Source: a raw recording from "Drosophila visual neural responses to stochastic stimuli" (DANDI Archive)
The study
The authors manipulate ion channel expression in single neuron types of the fly motion-detection circuit and ask how the timing of excitatory and inhibitory inputs relates to the speed tuning of the direction-selective T4 (light edges) and T5 (dark edges) cells.

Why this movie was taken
It is one of many recordings, across control and manipulated flies, and was not chosen for what it shows. By its label (T4T5_GC6f_Tm3) this living female fly is a genetic control: Tm3 driver, no manipulation. T4 and T5 express GCaMP6f, brighter when calcium rises. Left panel: fluorescence in the optic lobe. Right panel: dF/F against each pixel's 25th percentile in this clip, from -54.7% (black) to +533.1% (white). The clip covers 0 to 59.69 s of a longer session (raw frames 1-780 of 12762), 4 raw frames averaged per frame, about 0.31 s apart; times assume the stated 13 Hz (the series header says 3 Hz, taken to be an error). Visual stimuli were used in the session, but what was shown and when is not stored. Frames appear already motion-corrected: black margins and jumps can occur, and 44 raw frames were shifted back. Horizontal stripes or uniform flicker are probably stray stimulus light. Scale not recorded; view may be rotated or mirrored.

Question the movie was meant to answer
Does calcium in T4 and T5 change during the session in a control fly, and if so where and when?

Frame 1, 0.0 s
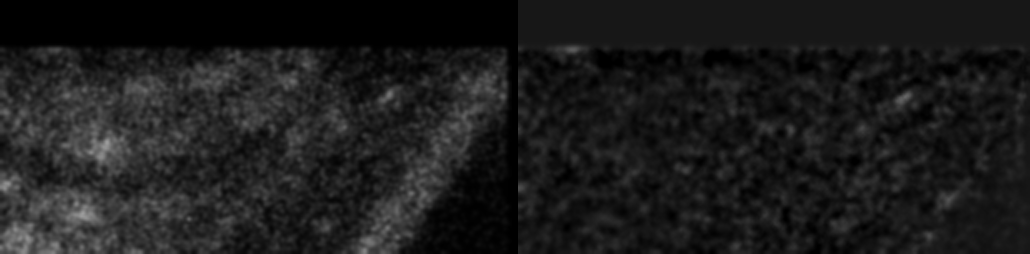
T4 and T5 neurons are close to their resting calcium level as the clip opens. These cells are the first strongly direction-selective neurons in the fly's motion pathway. From other work, T4 dendrites in medulla layer 10 compare inputs from neighbouring points in visual space, with Mi1 and Tm3 supplying fast excitation and Mi9, Mi4, C3 and CT1 supplying inhibition at offset positions. T5 does the equivalent for dark edges in lobula layer 1. Both send axons to the four lobula plate layers, one per preferred direction. An edge moving the preferred way depolarises the cell, opens calcium channels and brightens GCaMP6f. The wider study alters channels in input neurons to shift this timing; here Tm3 carries only its driver, so responses should be those of an intact circuit.

Resting GCaMP6f outlines a broad, patchy neuropil, probably the lobula plate with its axon terminals, and a separate oblique band, possibly a dendritic layer; without a scale or orientation I cannot settle which. Across most of both, dF/F sits near baseline with fine mottling that looks like photon noise, including in the close-up. One small spot between them is modestly raised, perhaps a single active neurite, though one frame cannot exclude noise or residual motion.

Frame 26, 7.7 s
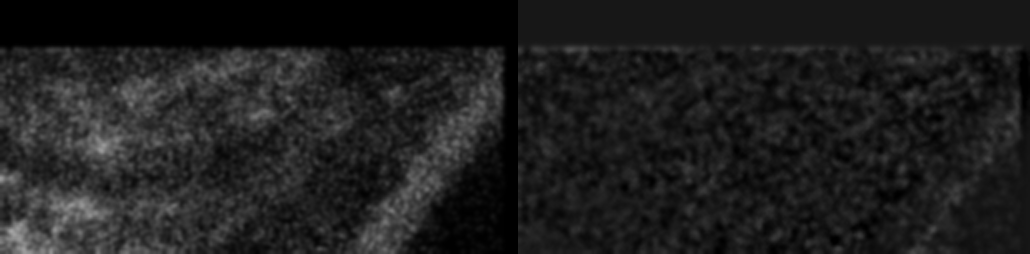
T4 and T5 remain near resting calcium for these first 8 s: neither the broad neuropil nor the oblique band shows a rise in dF/F that outlasts the frame-to-frame mottling. From other work, these cells stay quiet in the absence of suitable motion because inhibition and a high calcium threshold suppress weak or badly timed input. Stray light in the tissue-free area beside the band also stays low and steady, which suggests a dim or static screen with no large bright edge crossing it. The stimulus itself is not stored, so motion elsewhere in visual space remains possible.

The small spot between the two regions is present in every frame in nearly the same place, so it is a real structure rather than noise. It dims only by about a quarter by 7.7 s. GCaMP6f signals typically decay within about a second, so this slow drift is more likely a permanently labelled neurite slipping slightly in focus than a calcium event. The faint rise along the band's outer edge at 7.7 s probably reflects tissue displacement, since the band's interior does not brighten with it.

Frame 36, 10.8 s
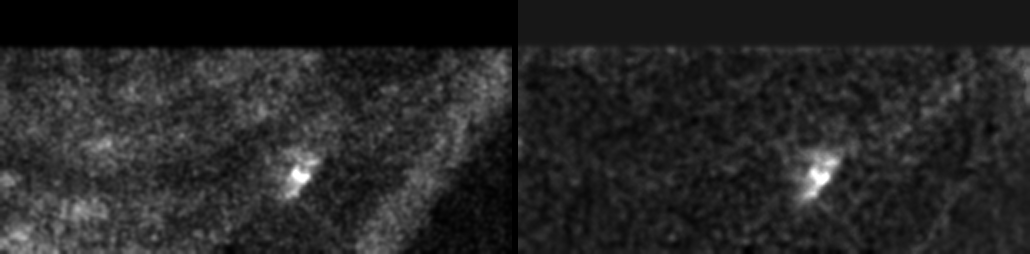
A small group of T4/T5 processes between the broad neuropil and the oblique band abruptly raises its calcium, the first strong response in the clip. This site is indistinguishable from background through 10.2 s, shows a faint start at 10.5 s, and by 10.8 s has a dF/F near the top of the scale, so GCaMP6f rose several-fold in at most about 0.6 s. That speed fits depolarisation opening voltage-gated calcium channels. The patch has several lobes with a dimmer fringe, suggesting clustered terminals or branches of one or a few cells, while the rest of the neuropil stays at rest.

From about 8 s, stray light in the tissue-free area beside the band climbs to about twice its earlier level. This is not calcium; it most likely means that the screen is brightening as a light edge enters. Edges of that polarity drive T4 rather than T5 [PMC5582866], so T4 terminals are the likely responders. T4 and T5 are retinotopic, so an edge moving through a small part of visual space would produce such a confined response. The first stretch of the band also brightens faintly, though slight tissue slip could account for that here.

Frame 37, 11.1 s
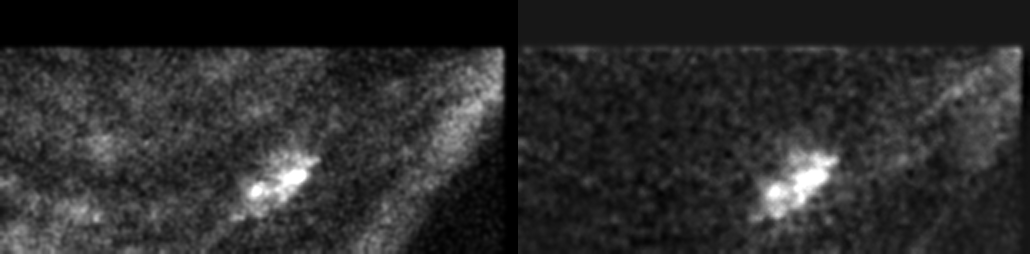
Calcium now rises in more T4/T5 processes right beside the first group, while that first group stays near the top of the dF/F scale. The active zone lengthens in one direction, roughly parallel to the oblique band, and within about 0.3 s a separate bright lobe with a dimmer tail appears where there was at most a faint fringe at 10.8 s. The tissue has slipped only slightly in the plane, far less than the extension of the patch.

The band responds as well: its first stretch now brightens across its whole width, so slip along its edge cannot be the cause. If the band is a dendritic layer and the strip holds axon terminals, dendrites and terminals of the same retinotopic columns are becoming active together.

Because T4 and T5 are retinotopic, an edge crossing neighbouring receptive fields would recruit neighbouring processes in sequence like this. The first lobes stay bright because GCaMP6f decays over a few tenths of a second. Calcium reaching further branches of the same cells could look similar. The rest of the broad neuropil stays at rest, so the response is still local.

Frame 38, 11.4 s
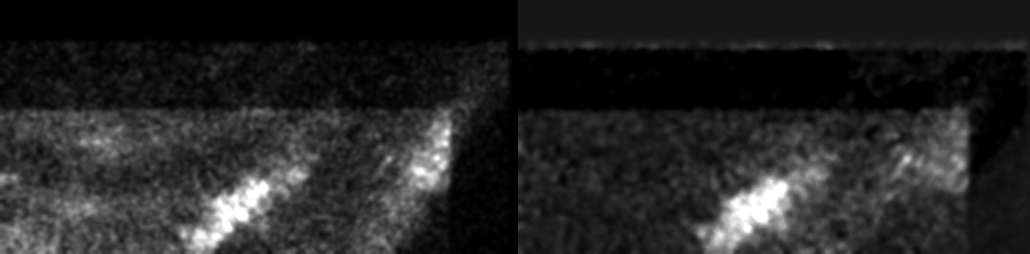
The T4/T5 response advances along the strip and now fills a longer, more continuous length of it. The strip extends past the first lobes, while its earliest part, among the brightest at 11.1 s, falls to a dim tail: more retinotopic neighbours enter the response as the first ones decay, as a moving edge would produce. The fall is about two- to threefold in 0.3 s, which GCaMP6f can follow; its half-decay was roughly 0.3 s in hippocampal dendrites [PMC5138832].

The oblique band brightens too, and its brightest stretch has moved along it in the same direction as the strip's. Parallel progress in two separate regions suggests dendrites and terminals reporting one stimulus.

The partly filled margin shows that some raw frames averaged here needed a large shift, whether the fly moved or the bright signal misled the alignment. After that shift the resting patches of the neuropil match their usual pattern as closely as in undisturbed frames, so a different depth is unlikely. Blending of displaced frames could still lengthen the strip a little and hide part of the band.

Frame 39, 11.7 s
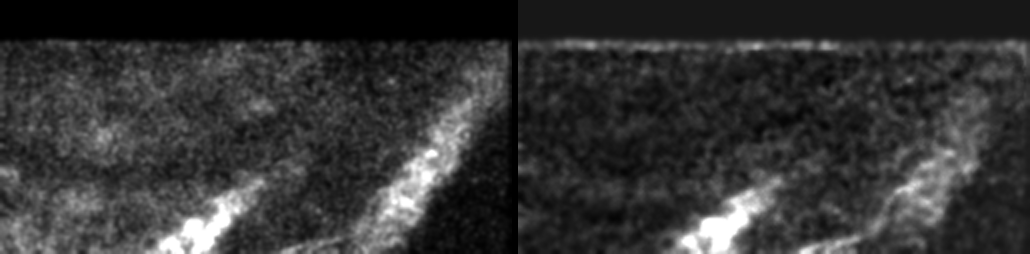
Calcium in the active T4/T5 processes now peaks farther along the strip. The lobes that were brightest at 11.4 s have dimmed to a grey tail, while those at the far end, at the edge of the imaged area, have risen to the top of the dF/F scale. The resting patches of the broad neuropil keep their pattern and shift only slightly, so neither slip nor a change of depth easily explains this. An edge probably crosses neighbouring receptive fields, and each retinotopic group decays as the next depolarises.

The oblique band gives its own strong response: one stretch more than triples in raw fluorescence, across its full width and with a beaded texture, farther along than at 11.4 s. Calcium is therefore travelling along the band and the strip together. A fine process joins this part of the band and runs toward the strip, probably an axon or small bundle filling with calcium between them.

Together these suggest T4 dendrites in the medulla, their axons, and their terminals in the lobula plate responding to one light edge. The identification rests on the pattern, since the cells are not separately labelled. The remaining neuropil stays at rest.

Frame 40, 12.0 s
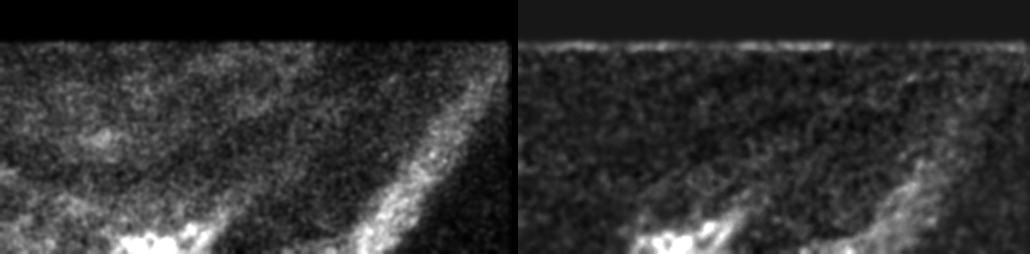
High calcium in T4/T5 has moved farther along the same path: processes just beyond the 11.7 s peak are now near the top of the dF/F scale, while the upper part of the strip has dropped to a dim tail. The resting patch in the broad neuropil keeps its appearance and nearly the same position, so sliding or refocusing explains little of this. An edge crossing successive retinotopic receptive fields remains the likely cause.

The band's response has moved with it. Its brightest stretch is now close to the end where the fine process joins, and the part that peaked at 11.7 s is dimming. Such ordered travel along the band is hard to produce by a change of depth and supports a dendritic calcium wave. The fine process itself has nearly faded, as an axon would once the edge has left its dendrite's field.

Processes behind the front lose half or more of their signal in 0.3 s, close to what GCaMP6f decay allows. Most of the neuropil remains at rest.

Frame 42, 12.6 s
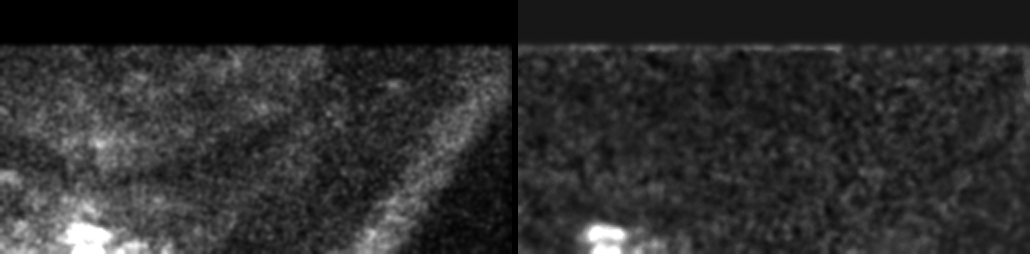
Calcium keeps travelling through T4/T5, passing to processes still farther from the oblique band along the edge of the broad neuropil. At 12.3 s the response is broad and weaker in dF/F. By 12.6 s it is a compact, near-saturated pair of lobes, with only dim traces trailing behind and the earlier strip back near baseline. The resting patch inside the neuropil has barely moved, so in-plane slip cannot carry the signal this far. Steady progress in one direction since about 11 s best fits an edge recruiting retinotopic neighbours in turn.

The oblique band's wave leaves the imaged area at the same time: what remains at 12.3 s sits at the end where the fine process joins, and by 12.6 s it is nearly gone. Its decay over about 0.6 s suits GCaMP6f. Stray screen light is still climbing, so a light edge is probably still crossing. The rest of the neuropil stays quiet.

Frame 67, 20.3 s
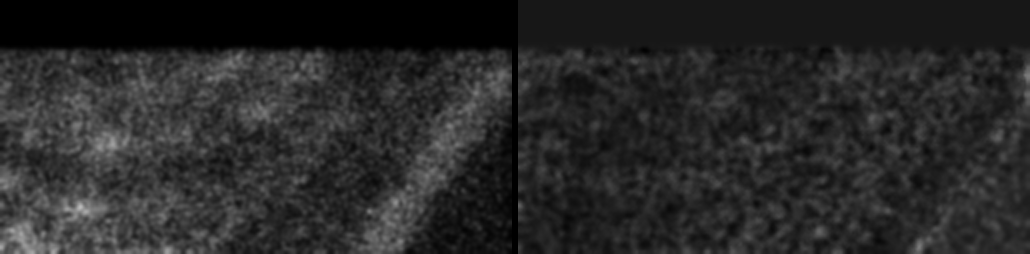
T4 and T5 have returned to resting calcium and stay there, so the travelling response now looks like a single bout lasting about 3 s. The last active lobes fall from near the top of the dF/F scale to a faint remnant by 13.8 s, and this is gone by 15.1 s. That fits GCaMP6f decay once calcium entry stops and pumps clear the cytosol.

The resting patches of the broad neuropil, including one right beside those lobes, keep their places as the lobes vanish, which favours real calcium over a change of depth. These patches probably mark denser or more strongly labelled processes rather than activity.

Stray light reaches a high plateau by about 14 s and holds it to 20 s, lifting the whole field evenly. This is probably a bright, static screen after the edge has passed. The cells' silence under it shows that they answered the passage of the edge and not brightness itself, as direction-selective cells should. No second response appears in this interval.

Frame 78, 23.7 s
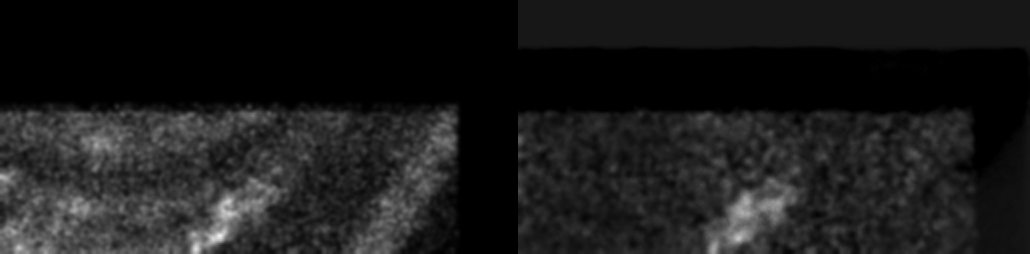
A second calcium rise begins in T4/T5, after about 8 s without another bout. The cells stay at rest through 22.5 s, except for a faint rise from about 21 s in a small spot at the far margin of the neuropil. From 22.8 s GCaMP6f brightens weakly at the band-side end of the strip used by the first bout. The rise then moves along the strip, parallel to the band, and by 23.7 s a lobed patch stands several-fold above baseline while the starting end has faded. Travel is therefore already visible, in the same direction as the first bout.

Stray screen light has been falling since about 21 s, so this time a dark edge is probably replacing the bright screen. Dark edges drive T5 rather than T4 [PMC5582866], so T5 terminals probably carry this weaker response. The oblique band shows no rise, as expected if it holds T4 dendrites in the medulla, since T5 dendrites lie in the lobula [PMC6338461].

The image jumps between 23.4 and 23.7 s, but the rise had started while the tissue was steady, and the resting patches match their usual pattern, so refocusing is not needed to explain it.

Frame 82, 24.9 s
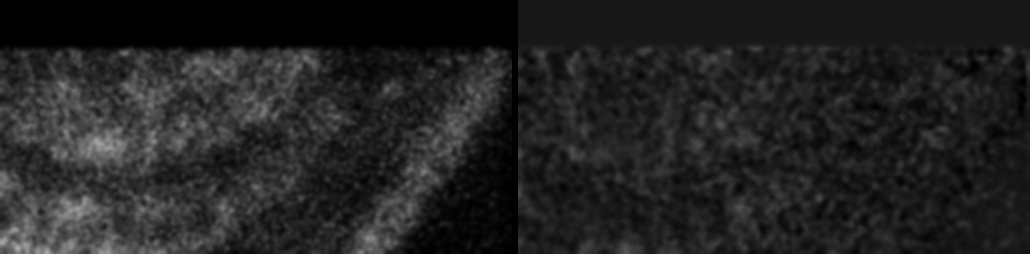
The second T4/T5 response keeps travelling by the same route as the first. From 23.7 s the calcium peak passes to processes progressively farther from the oblique band, until at 24.6 s only two small lobes remain at the edge of the imaged area. By 24.9 s dF/F there is near baseline, with at most a faint trace.

The image resettles between 23.7 and 24.0 s, but the band and resting patches then barely move while the peak keeps advancing, which favours retinotopic neighbours depolarising in turn. The bout uses the same strip on the band-facing side of the neuropil as the first, in the same direction, about 12 s later. One lobula plate layer serving one preferred direction would give this, since T4 and T5 of the same preference share a layer [PMC5582866].

Stray screen light is still falling, consistent with a dark edge and hence with T5, while the oblique band stays at rest. The response may continue beyond the imaged area, so its full duration cannot be read.

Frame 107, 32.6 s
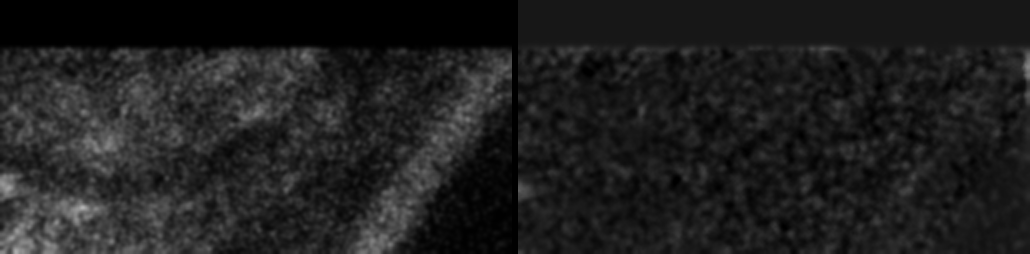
T4 and T5 return to resting calcium for most of this interval, after a weak tail to the second bout. At 25.5 s, less than 1 s after the travelling lobes faded, a small bright spot appears at the neuropil margin farthest from the oblique band. Neighbouring processes there, including one dense resting patch, then rise by about half above baseline between 26.5 and 27.4 s and are back near rest by about 28 s. The rise is far below either travelling response, and a patch deeper in the neuropil is also slightly raised until about 26 s.

The tail lies where the second bout was heading, and stray screen light reaches its lowest level as it begins. A dark edge reaching the last imaged receptive fields, still weakly driving T5, is therefore a plausible cause. Other subtypes with a less preferred direction could contribute.

From about 28 to 32.6 s the field is quiet under steady low stray light, so the cells do not signal darkness as such. The oblique band stays at rest.

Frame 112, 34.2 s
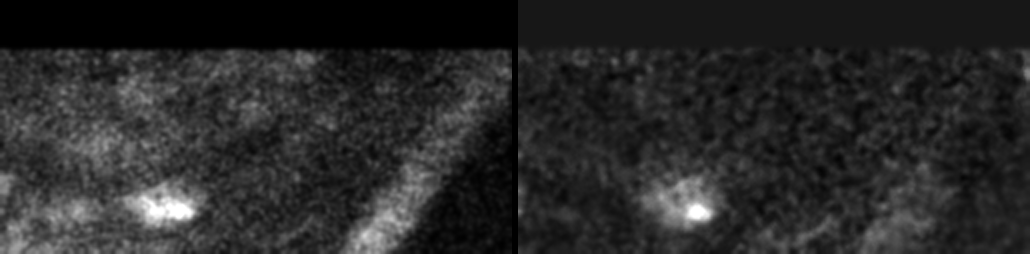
A third calcium response sweeps through T4/T5, this time toward the oblique band, opposite to the first two. GCaMP6f starts to rise at 32.9 s in processes at the neuropil margin farthest from the band. Bright lobes follow at 33.5 s, then a compact patch nearer the band at 33.8 s, which by 34.2 s extends further and holds a near-saturated core. The resting patches and band barely move, so tissue slip cannot carry the signal.

For most of its course this signal runs in a strip beside, and one step deeper into the neuropil than, the strip used by the first two bouts. From other work, lobula plate layers for opposite directions lie next to each other, with front-to-back in layer 1 and back-to-front in layer 2 [PMC5582866]. So a different direction-selective subtype is probably responding to an edge moving the opposite way.

Stray screen light rises again from about 33 s, which points to a light edge and T4. At 34.2 s the band brightens across its width at the end beside the reappearing fine process, probably T4 dendrites and axon joining in.

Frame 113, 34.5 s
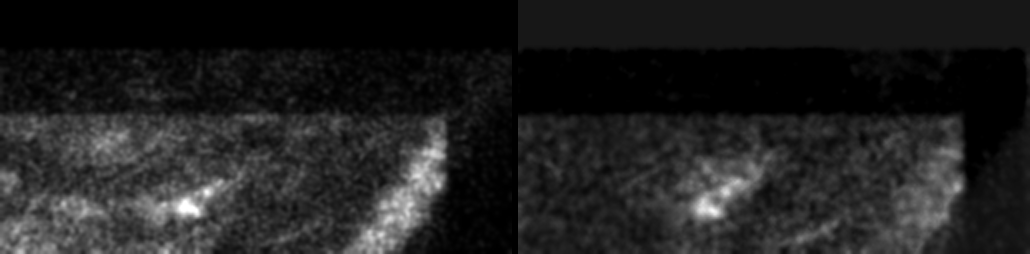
Calcium continues toward the oblique band in the third T4/T5 response. The compact core dims from near-saturation, while a narrow, beaded extension brightens from it where dF/F was close to baseline at 34.2 s. This suits an edge, moving opposite to the earlier ones, recruiting retinotopic neighbours in the deeper strip.

The image jumps here, as it did at 11.4 s. The resting patches stay nearly in place after correction. Calcium rose more than a second before the jump, so the jump did not trigger it; the fly may be reacting to the same stimulus, or the bright moving signal may mislead the alignment.

The band now brightens along most of its visible length, and its peak has moved away from the end where the fine process joins, the reverse of its course in the first bout. A fine process still shows beside it. The band thus reverses direction together with the strip, which a change of depth would not be expected to do. Dendritic calcium in T4 is the better reading.

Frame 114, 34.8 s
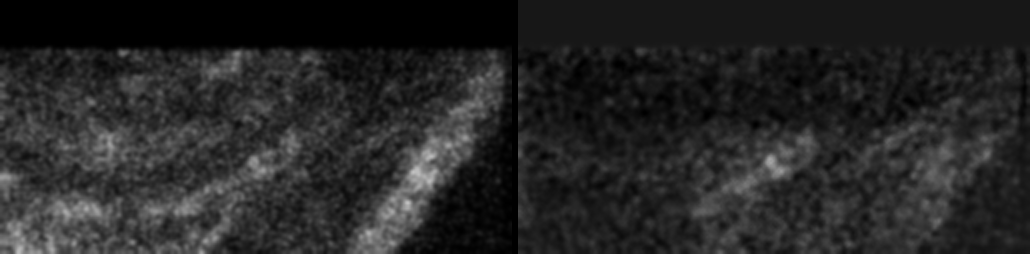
Calcium in the third T4/T5 response moves another step toward the oblique band and weakens. The processes that held the bright core at 34.5 s fall to a dim tail, while two small lobes at the far end of the beaded extension, only faintly raised before, now carry the peak at well below the earlier dF/F. The direction matches the sweep since 32.9 s, so an edge recruiting retinotopic neighbours still fits.

The core loses roughly a third to two-thirds of its signal in 0.3 s, the same pace as in earlier bouts with and without a jump, and compatible with GCaMP6f decay. The resting patches look much as usual, so refocusing is not needed to explain the dimming.

The band's brightest stretch has moved on again, toward the end where the first bout began. The fine process beside its other end has disappeared, while a faint streak appears higher up on its inner side. Different axons lighting in turn, each linked to the dendrites and terminals active at that moment, would look like this.

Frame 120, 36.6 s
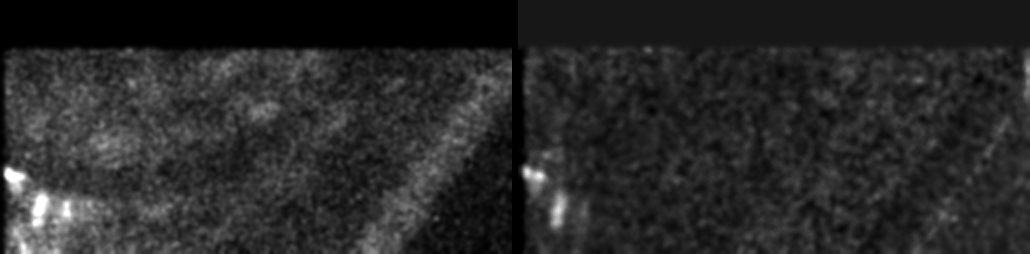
The third T4/T5 response finishes its run toward the oblique band, then a fourth begins in a different part of the neuropil. At 35.1 s GCaMP6f brightens near the far end of the strip, and at 35.4 s the signal reaches farther along it, ending in a small bright spot. A thin process between strip and band lights up alongside, well away from the one seen at 34.2 s, so it is probably another axon, belonging to the next retinotopic columns. The band's brightness has moved to the same end. By 35.7 s the strip and process are almost gone, a loss as fast as after earlier fronts and within reach of GCaMP6f decay.

The cells rest only briefly. From 36.0 s calcium rises at the neuropil's margin, opposite the band, and by 36.6 s several separate lobes are near saturation. The resting patches hold their places, so lateral slip cannot explain this. The rise spreads inward from the edge of the imaged area, in line with the strip just used and in the same direction. Stray screen light is still climbing, so T4 cells meeting a light edge are again likely, though why this margin responds a second time is unclear.

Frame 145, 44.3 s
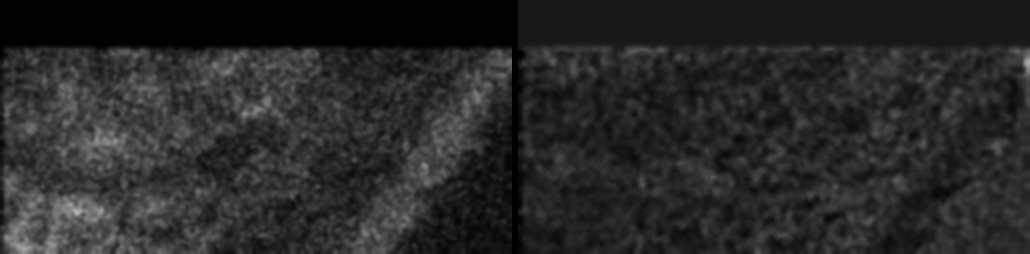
The fourth T4/T5 response takes one further step and dies away, and the cells return to resting calcium without a full sweep. The lobe at the edge of the imaged area peaks at 36.6 s and is back at baseline by about 38.2 s. The neighbouring lobe follows with a similar course, while the next one, a step nearer the oblique band, peaks only at 37.2 s and fades by about 39 to 40 s. The later peak of the inner lobe fits an edge recruiting one more retinotopic neighbour, though activity never crosses the neuropil.

This gradual loss over 2 to 3 s, with the resting patches holding their places, looks like GCaMP6f decay and calcium clearance rather than refocusing. The patch left beneath the lobes probably marks dense labelled terminals.

Stray screen light levels off at about 38 s and stays high to 44.3 s, as it did after the first bout. The cells are again silent under a bright but apparently static screen, so they signal moving edges and not brightness.

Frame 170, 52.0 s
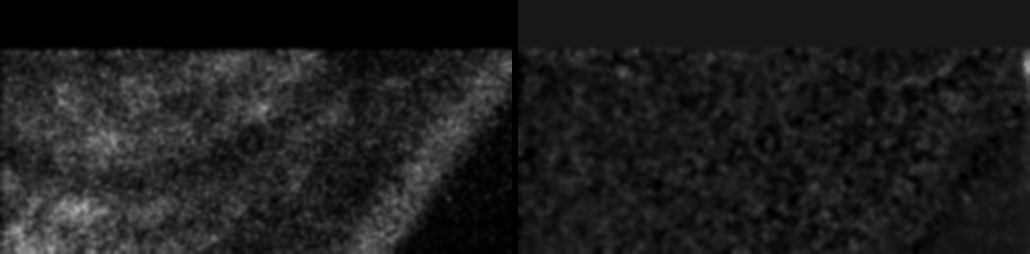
T4 and T5 produce a fifth calcium response, a weaker sweep toward the oblique band, then return to rest by 48.0 s and show no further bout through 52.0 s. It starts at 45.2 s and is strong by 45.5 s in one of the dense patches near the neuropil's margin opposite the band, so these patches contain processes that can respond. The active site then steps along a curved strip: two lobes at 45.8 s, a separate lobe nearer the band at 46.2 s, and from 46.8 s a curved stretch nearer still, peaking at 47.1 s and nearly gone by 47.7 s. Such continuous steps make an edge crossing retinotopic neighbours much likelier than separate activations.

It follows the deeper strip used by the third bout, in the same direction, so the same lobula plate layer and preferred direction are probably involved.

Stray screen light has begun to fall from its plateau as the response starts, pointing to a dark edge and therefore to T5. The oblique band stays at rest, as in the second bout. Band activity thus accompanies the light-edge sweeps but neither dark-edge sweep, which fits a band of T4 dendrites in medulla layer 10.

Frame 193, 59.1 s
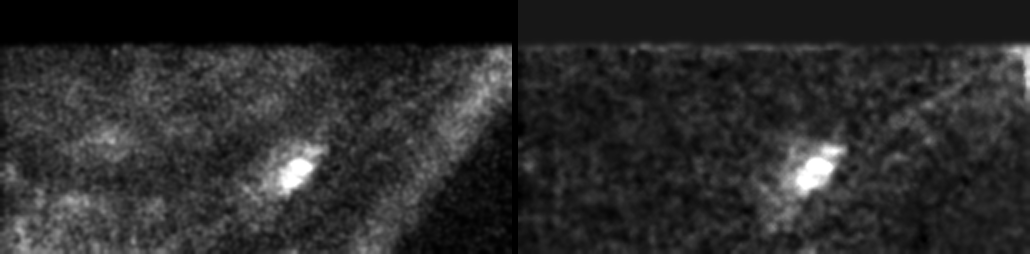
T4/T5 calcium rises strongly for a sixth time, after staying at rest through 58.5 s. A narrow streak appears at 58.8 s, and by 59.1 s GCaMP6f is near the top of the dF/F scale in a compact, lobed group of processes between the broad neuropil and the oblique band, where the first bout began. The rise therefore takes at most about 0.6 s, as it did then. A dim fringe on the neuropil side could be weaker neighbours; travel is not yet clear.

Stray screen light has been rising since about 57 s, so a light edge driving T4 is again likely. The starting stretch of the band is also brightening. The tissue drifted noticeably between 55 and 57 s with no response, so displacement alone does not produce such signals.

Counting the third and fourth bouts together, responses recur every 10 to 14 s, each beginning as stray light starts to rise or fall. This makes a repeated stimulus of alternating light and dark edges far likelier than spontaneous activity.

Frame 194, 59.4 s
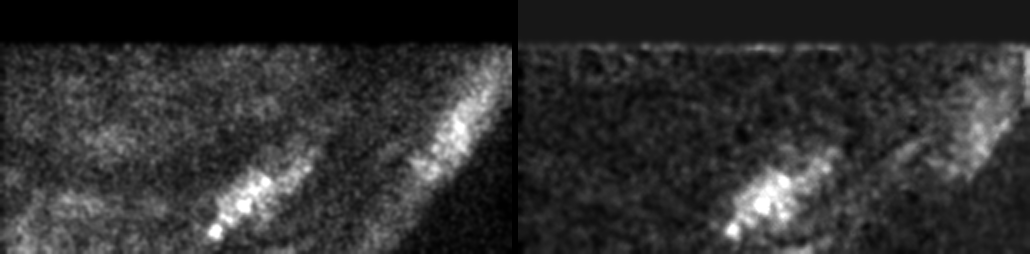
Calcium in the sixth T4/T5 response moves away from the oblique band, the direction of the first two bouts and in the same strip. The lobes that were near saturation at 59.1 s fall to a dim tail, while processes farther along the strip rise, ending in a small bright spot. The new peak lies over the dim fringe seen at 59.1 s, so that fringe was probably the leading edge. The resting patches hold their places and keep their pattern, so neither slip nor refocusing explains this, and an edge recruiting retinotopic neighbours in turn fits again. The core loses about half its signal in 0.3 s, which GCaMP6f decay allows.

One segment of the band also brightens across its width, roughly tripling in raw fluorescence. It lies farther along the band than the stretch that was brightening at 59.1 s, so the band carries a wave in step with the strip. With stray screen light rising, this is probably T4 dendrites and terminals responding to the same light edge.

